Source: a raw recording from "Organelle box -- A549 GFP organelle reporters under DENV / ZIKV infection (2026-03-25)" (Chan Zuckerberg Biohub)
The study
Live A549 human lung adenocarcinoma cells, each well carrying one GFP-tagged organelle marker, were imaged in 3D every 6 h on a spinning-disk confocal under four conditions: two uninfected replicate wells, Dengue virus and Zika virus. The collection allows organelle markers and label-free cell appearance to be compared with and without infection.

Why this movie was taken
It is one field of an uninfected control well (A4) for the SLC3A2 marker, one of 17 uninfected fields (wells A4 and B4), against 9 Dengue and 9 Zika fields. Left: GFP-tagged SLC3A2, a plasma-membrane marker, as a maximum projection that may not span the whole cell depth; gamma 0.7, fixed contrast, brightest parts can saturate. Right: label-free phase reconstructed from brightfield, one plane. There is no nuclear or infection channel. Four frames, at 0, 6, 12 and 18 h after the first frame; 0.353 µm per pixel. Cells can move, divide or detach unseen between frames. No correction for bleaching, drift or focus. Fields of one well may overlap and are not independent replicates. The field was not chosen for any event.

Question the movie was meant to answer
Without virus, do the SLC3A2 signal and the number, shape and arrangement of the cells change over 18 h, and if so, how?

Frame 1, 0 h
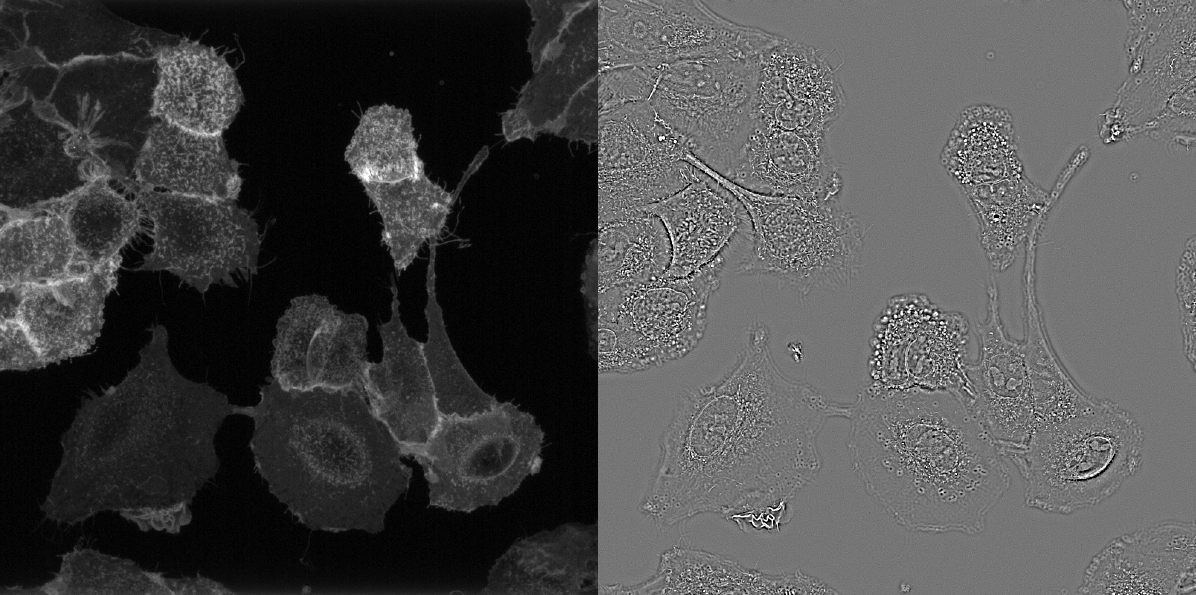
These A549 cells, an epithelial line from lung adenocarcinoma, carry GFP on SLC3A2 (CD98hc), the heavy chain that brings amino-acid transporters such as LAT1 and xCT to the plasma membrane and also binds β-integrins (PMC10562705). In other cells it is internalised and recycled through endosomes (PMC4594993). The signal therefore outlines the cell surface, and this uninfected well tests how much it and the cells change over 18 h without virus.

The culture is subconfluent, covering about half the field with adherent cells in islands separated by bare substrate, so they have room to spread, migrate and divide. SLC3A2 lines cell-cell borders, where two membranes lie together, and fills fine filopodia and retraction-fibre-like threads at free edges. Two central cells extend long, narrow processes toward the bright pair above, and a thin bridge joins two broad, flat cells; whether it is a migration tether or a remnant of division cannot be told. Beside them, a curved SLC3A2 line runs between two nuclei in a compact patch, so this is probably two cells, perhaps recent daughters. Compact cells often have bright, stippled surfaces, probably microvilli or ruffles, whereas flat cells are dim, so brightness may reflect membrane packed per area as well as expression. Puncta around one flat cell's nucleus could be endosomes or upper-surface folds. No cell is fully rounded, but one compact cell in the left island lacks a clear nuclear outline and is tethered to its neighbour by short fibres, so it may be starting to round for mitosis. A few compact cells have beaded margins, possibly small blebs, but blebbing is not widespread.

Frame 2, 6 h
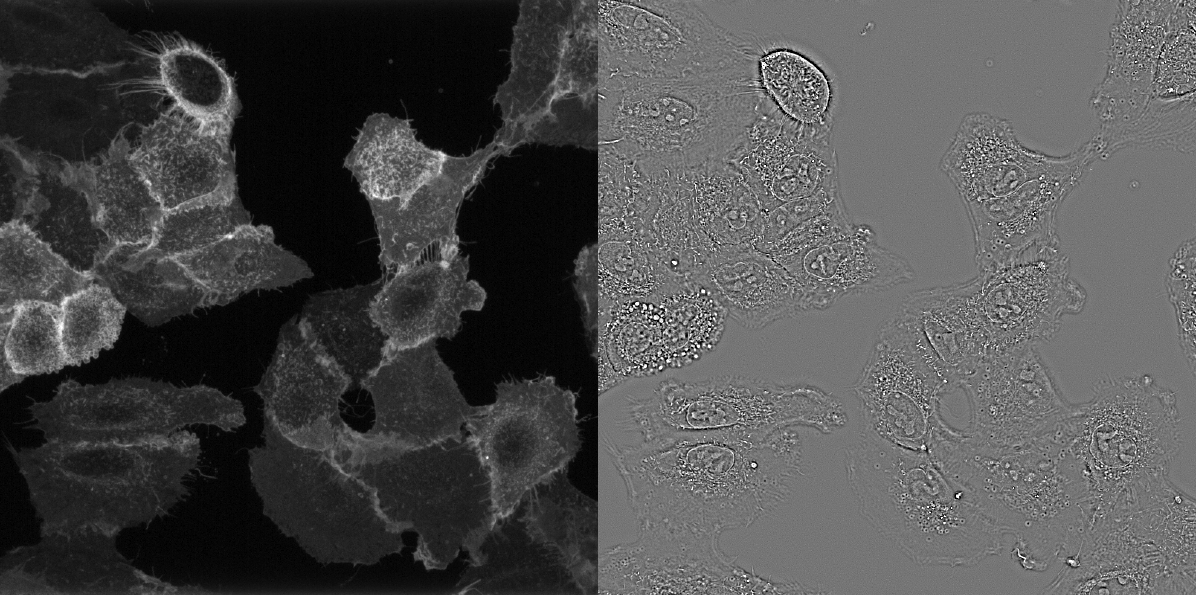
The uninfected culture is still spreading, migrating and probably proliferating, and its islands are joining: cell cover rises from about 53% to 66% of the field. At the top of the left island, a cell has rounded up with a bright SLC3A2 rim, a sharp phase edge and retraction fibres anchoring it to its former footprint. No nuclear outline is clear, so it is probably in mitosis; its dark centre likely reflects a projection that misses its upper surface. Where one flat cell lay at lower left, two now abut, each with a nucleus; division is likely, but migration is possible.

The central cells have rearranged around a small bare gap. The lower cell of the bright pair has flattened, covering about half as much area again (roughly 520 to 800 µm²), and touches the upper-right island and, through fine membrane threads, the cell below. Its dense stipple has thinned, as expected if surface folds open out when a cell spreads. Its SLC3A2 signal per area fell only about 10%, however, and its partner, which spread less, dimmed by a similar amount, so this cell gives little evidence that spreading dilutes the marker. At the left edge two compact, bright cells have beaded margins, possibly small blebs, but neither is detaching. SLC3A2 stays mainly at the surface and cell-cell borders.

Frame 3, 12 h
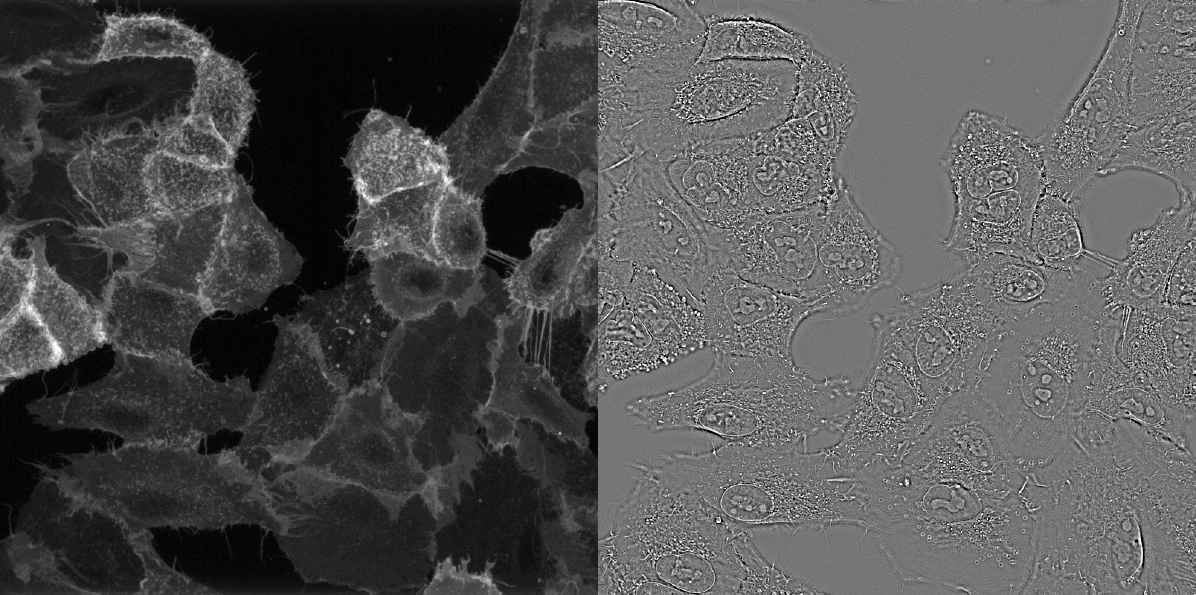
The uninfected cells keep multiplying in the field and joining, turning the islands into a more continuous sheet that covers about 81% of it. The rounded cell is gone. Three bright, stippled cells now occupy its neighbourhood: an arched cell, an edge cell with a paired or lobed nucleus, and a small wedge between the edge cell and the island. Mitosis has probably finished and its daughters re-adhered, as daughters in other cultures respread over their mother's footprint (PMC7614879), but which of these are daughters cannot be told, since neighbours are equally bright.

Flat neighbours have sealed the small central gap, and the left and central groups now touch. At the right, cells that have entered the earlier bare space are linked by straight, parallel SLC3A2-positive threads, one set spanning a bare gap and another crossing a dim cell. Their straightness suggests tension; they may be retraction fibres from cells that met and pulled apart since 6 h, or tethers between approaching cells. Beside the bright central pair there is one more compact cell, from either division or migration.

The lower cell of that pair has returned to about its 0 h area, with threads and ridges over its surface. Its signal per area has recovered, but so has its partner's without a matching change in area, so membrane packing and expression cannot be separated here. A dim cell below it shows several bright SLC3A2 spots, at least one a ring about 2 µm wide, and one at the end of a curved thread. That arrangement fits migrasomes, which form on retraction fibres (PMC5674152), left by a neighbour, though macropinosomes or endosomes remain possible. Phase shows no widespread blebbing.

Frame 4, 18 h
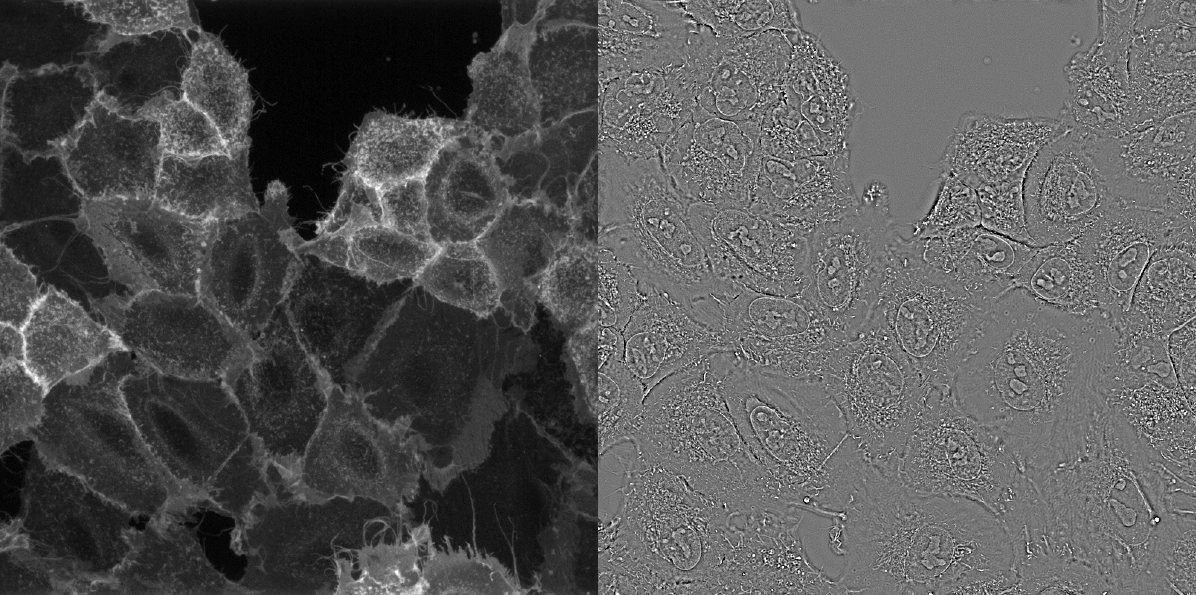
The uninfected cells have nearly completed a sheet, covering about 90% of the field. The bare gap at upper right and most lower-left gaps are filled, and the left group now meets the bright central cluster below the one large opening left. Added cells account for much of this: visible nuclei have risen from about 38 to about 44 since 12 h, while covered area per nucleus stays near 900 µm². The cluster contains more small, compact cells than at 12 h, including two small wedges where the lower cell of the bright pair lay; these could be its daughters or arrivals. No cell is clearly rounded in mitosis now. A very bright cell group also reaches in from the lower edge, with curled SLC3A2-rich filaments extending over its dim neighbours.

The bright parallel threads at the right are gone, and cells cover the bare gap they spanned; only fainter threads lie across a flat cell nearby. Between two flat cells, the border is a broad SLC3A2 band, probably overlapping lamellae. The cluster of bright spots and the ring in the dim cell have also disappeared, so they were transient. A granular, SLC3A2-positive knob at the opening's edge may be a retracting protrusion or cell fragment; there is no widespread blebbing.

Across 18 h without virus, coverage and contacts increase and neighbours rearrange, while SLC3A2 stays mainly at the surface and borders. Brightness still varies between cells: compact, stippled ones remain brighter than flat ones.

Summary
SLC3A2 is the heavy chain that carries amino-acid transporters to the plasma membrane and binds β-integrins (PMC10562705), so its GFP tag shows how these epithelial cells arrange their surface as they grow and move. At 0 h the uninfected cells form separate islands, with SLC3A2 along borders, filopodia and long processes. By 6 h the islands are joining, and one cell has rounded up, probably in mitosis, with retraction fibres holding its former footprint. By 12 h three bright, compact cells occupy that neighbourhood, probably including its daughters. Flat neighbours have closed the central gap, while taut threads at the right link cells across a gap and over a dim cell. By 18 h that gap is covered and a nearly continuous sheet surrounds one large opening and a few small gaps. Covered area per nucleus stays near 900–1,000 µm², so added cells, from division and arrival, fill the substrate more than wider spreading does. Throughout, SLC3A2 stays mainly at the surface and borders; compact, stippled cells usually look brighter than spread ones.

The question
The movie answers this largely for this field. Cell cover rises from about 53% to 66, 81 and 90%, and visible nuclei from about 24 to 28, 38 and 44, counted by eye and including cut-off cells, although migration into the field cannot be separated from division. Isolated islands with long processes (0 h) become a nearly continuous sheet of flat and compact polygonal cells (18 h); 6 and 12 h show the joining and rearrangement. Three other control fields also fill, for example from 36 to 60% and from 53 to 83%. SLC3A2's main location does not change, but its pattern follows new contacts. Its mean signal per covered area rises modestly, by about 18% with the display gamma undone, against −2 to +16% in those fields, so no large gain or loss appears. Almost nothing is saturated; projection depth, overlapping cells and uncorrected bleaching or focus still prevent reading this as amount per cell. Neighbouring fields are not independent, and this movie alone cannot show a viral effect.

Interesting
1. Bright cells stay grouped, notably at the left edge and in the central pair's cluster. This could reflect inherited expression differences, as well as membrane packing in compact cells. The grouping is clear, the cause uncertain: one cell spread by half without dimming more than its partner did. Frequent lineage tracking with full-depth signal and a second membrane dye would separate expression from packing.

2. A dim cell holds bright SLC3A2 spots at 12 h, at least one a ring about 2 µm wide and one at the end of a curved thread; the cluster is absent at 18 h. A neighbour's migrasomes fit the thread (PMC5674152), but macropinosomes or endosomes are possible and confidence is low. Dextran uptake, Rab5 and TSPAN4 markers, with imaging every minute, would distinguish them.

3. Straight threads link cells at 12 h, and by 18 h cells cover the bare gap one set spanned. They may be retraction fibres from separating cells or tethers that help cells meet; retraction fibres do guide daughters back over their mother's footprint after mitosis (PMC7614879). The threads are clear, guidance here speculative. Faster imaging with an integrin marker and laser cutting of the threads would test it.

